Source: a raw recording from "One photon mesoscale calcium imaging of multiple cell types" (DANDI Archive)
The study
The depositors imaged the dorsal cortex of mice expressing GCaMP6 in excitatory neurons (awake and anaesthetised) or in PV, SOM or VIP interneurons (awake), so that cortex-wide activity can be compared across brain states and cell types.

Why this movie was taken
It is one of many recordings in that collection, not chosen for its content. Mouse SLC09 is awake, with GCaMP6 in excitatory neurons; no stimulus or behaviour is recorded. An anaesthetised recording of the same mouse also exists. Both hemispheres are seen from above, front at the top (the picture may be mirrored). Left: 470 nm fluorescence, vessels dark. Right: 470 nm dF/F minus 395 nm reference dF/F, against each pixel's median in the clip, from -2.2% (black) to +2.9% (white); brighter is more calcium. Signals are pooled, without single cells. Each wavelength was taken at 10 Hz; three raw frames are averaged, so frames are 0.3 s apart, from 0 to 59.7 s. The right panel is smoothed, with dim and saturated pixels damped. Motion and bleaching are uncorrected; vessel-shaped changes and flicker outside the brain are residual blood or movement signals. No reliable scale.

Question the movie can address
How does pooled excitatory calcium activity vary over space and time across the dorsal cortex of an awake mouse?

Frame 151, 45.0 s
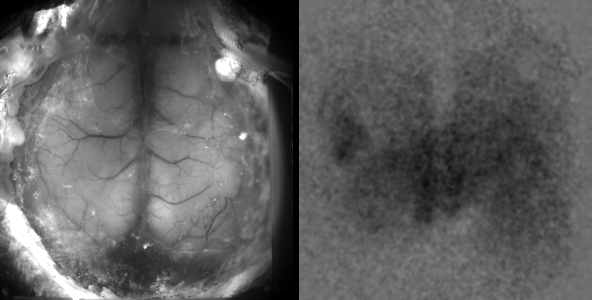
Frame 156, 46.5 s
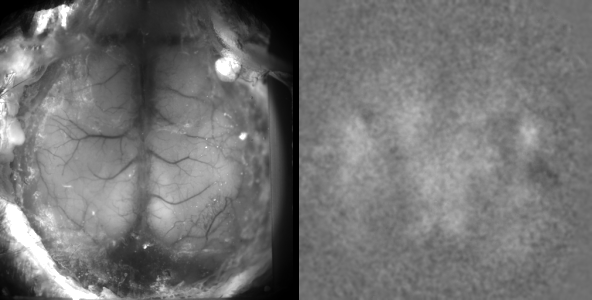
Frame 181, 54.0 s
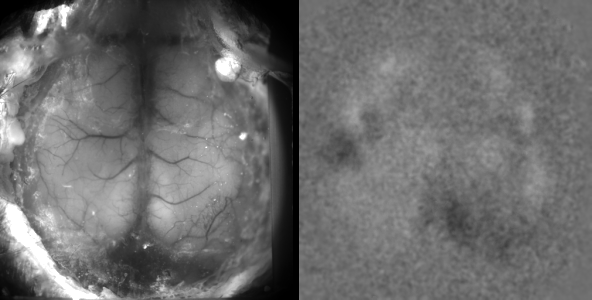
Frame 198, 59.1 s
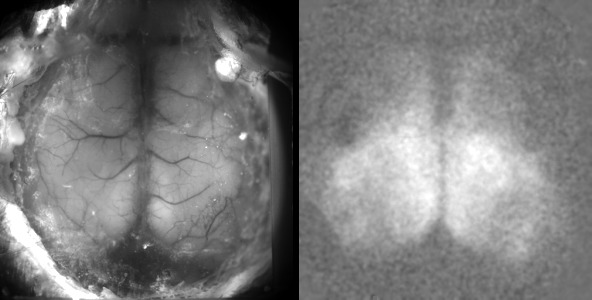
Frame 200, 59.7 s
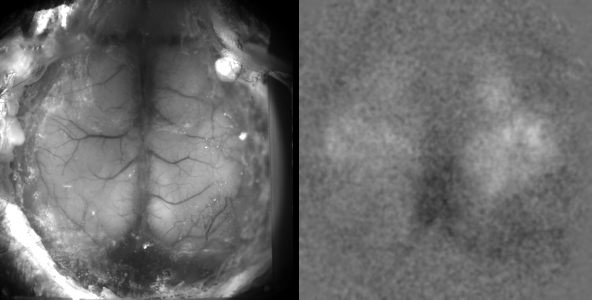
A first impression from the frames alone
The two brightest one-sided foci at 52.8 s become the two lowest spots about 1.2 s later, like a local negative echo. Seen in frames: at 52.8 s the strongest activity is one lateral patch and one posterior-medial patch in opposite hemispheres. At 54.0 s the deepest lows lie at nearly the same two places, while their mirror partners stay near median. A broad bilateral activation came between them (53.1 s). Similar reversals after about 1.2 s occur in the anterolateral arcs (21.9 to 23.1 s) and parietal cortex (39.6 to 40.8 s). Established: vessel dilation follows local activity by about a second, and active cortex can also adapt or recruit inhibition. Inference: each area may carry a local memory of its own activity, either vascular residue left by the 395 nm correction or neural after-suppression. The one-sided case is the most informative, because shared cortex-wide drive does not easily explain it.

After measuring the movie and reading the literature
One-sided "negative echo" is probably one coincidence
Two one-sided bright spots in one awake mouse's cortex were followed about a second later by dim spots at nearly the same places, but across 109 one-sided peaks in the same minute of film the average simply faded to zero, so this looks like a coincidence rather than a local echo.

Tests that could not be run come first: the full 10 Hz recording, the true 395 nm frames and electrophysiology were not available. What follows holds for one 60 s clip and five others.

Seen. In one awake mouse, activity at 52.8 s stood out at two one-sided places, left lateral and right posterior-medial cortex. At 54.0 s the two deepest lows lay about 7 and 16 px away, with mirror sites higher. The first reader described this correctly. The lows are modest (posterior z -1.06), the exact lateral peak pixel shows none (+0.06), and the posterior focus was strong from 0.3 s before to 0.3 s after, so 1.2 s is one choice among several.

Is it a rule? If cortex carried a local memory, the left-right difference, which removes shared drive, should reverse after one-sided peaks. Over 109 peaks in this clip the mean is -0.01% at 1.2 s (CI -0.08 to 0.08). An injected echo of gain 0.3 was recovered and 0.1 shifted map correlation below zero, but 0.05 barely did, so a weak echo remains possible. Comparable pairings were 8/196 at 1.2 s, 6/196 backwards, 8/188 at 3.6 s and 2.0% among distant pairs. None of 5 other movies gave a robust trough; SLC06 had -0.07% (CI -0.14 to -0.02), -0.02 with stronger correction, and the two interneuron movies are weak controls because their signals are slow.

Against this reading: strong left-right lows were commoner after events than baseline in 2 of 3 awake excitatory mice (0.23 against 0.13 and 0.12), the 1.2 s count is joint highest, and posterior asymmetry was at its 0.5th percentile.

The other reversals are mostly cortex-wide swings; the global negative lobe at 1.2-1.5 s goes when the global signal is removed.

Is it blood? The recovered 395 nm signal falls about 0.65% within 0.9 s of a peak, as delayed blood volume would. Weighting it 1.27 takes the mean local undershoot from -0.22 (CI reaching 0.01) to -0.07, but the vessel-scale slope is 0.98, so the weight is uncertain. Asymmetry in 395 nm did not deepen at the posterior focus; it did at the lateral one, so blood may contribute there.

Untested and inferred: the cause of the event. Coincidence is about 72% likely, vascular residue 12%, local suppression 10%. Averaged undershoot after resting GCaMP activations is already in print (PMC11792086). The probable source paper could not be opened. Nothing new is established; low interest.

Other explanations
1. Vascular residue of the 1:1 reference subtraction: about 12% as main cause. For: the 395 nm signal recovered as left-panel 470 minus right panel goes from -0.12 at the peak to -0.77% at +3 frames in the main clip (anaesthetised only -0.18 to -0.24), and its L-R part from +0.02 to -0.23; median pixel slope 470/395 is 1.27-1.28; with weight 1.27 the local mean at +4 goes from -0.22 (CI -0.44 to 0.01, so itself not clearly below zero) to -0.07. Whole-map 177-181 correlation is +0.11 in plain 470 nm but -0.33 after subtraction, so subtraction shapes the map reversal. At the lateral focus L-R 395 fell (+0.07 to -0.36). Against: vessel-scale slope is 0.98; with weight 1.27 the posterior low is still -0.73, mirror 0.00, and the lateral -0.36, mirror +0.47; at the posterior focus L-R 395 did not fall (-0.49 to -0.28).
2. Local neural after-suppression: about 10% for this event. For: lows survive stronger correction. Against: no mean one-sided trough in 109 events, nor one that survives in 3 other excitatory movies. Needs electrophysiology; untested.
3. Shared bilateral fluctuation: about 85% for the other two cited reversals, not the one-sided event. Global autocorrelation is -0.18 and -0.25 at lags 4-5, and +0.02, -0.02 with the global signal removed. SLC06 global is also -0.23 at lag 4 but +0.21 at lag 5; SLC07 is +0.10.
4. Movement, display or averaging artefact: about 6%. Foci are smooth, not vessel-shaped; saturation negligible, no repeated frames.

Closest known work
PMC11792086 (passages opened): nearest. Spontaneous GCaMP activations at rest are followed by a GCaMP undershoot; HbO follows by about 1 s; authors favour oscillation about a baseline and think blood residue unlikely after correction. Same: post-activation low in resting GCaMP. Differs: region averages, not a one-sided event. Left as new here: nothing established; only a bound that the one-sided part has no mean trough in this clip.
PMC5648115 (passages): GCaMP-to-HbO2 delay 0.65 s evoked, about 0.86 s cited for spontaneous; no local echo.
PMC11002944 (passages): excitatory GCaMP depression after electrical or visual stimulation, blood-corrected; differs in being stimulated.
PMC12119086 (passages): blood changes alter apparent fluorescence; isosbestic correction can be hard.
PMC11177117 (passages): 390-420 nm excitation is an established correction.
PMC6284571 (passages): spontaneous global waves and transient coactivations; no one-sided reversals.

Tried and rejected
Not possible here: 10 Hz activity-triggered averages over the full recording (the test the first reader asked for), the true 395 nm frames, electrophysiology. Regression of 470 on recovered 395: instantaneous keeps L-R lag-4 autocorrelation at 0.03; 7-lag gives 0.05 but was not relied on, since it can remove neural signal. First event-average script failed, redone. Source-paper searches by keyword failed; a later query was refused.
Processing: three-frame averaging (0.3 s) blurs timing and could hide a trough much shorter than 0.3 s; it should not create a 1.2 s one. "Low" means below the clip median. Reference subtraction alters the whole-map reversal (470 r=+0.11, subtracted -0.33). Recovered 395 comes from 8-bit panels, the right one smoothed and damped. The clip is 600 of 2089 raw frames, so excerpting limits power.

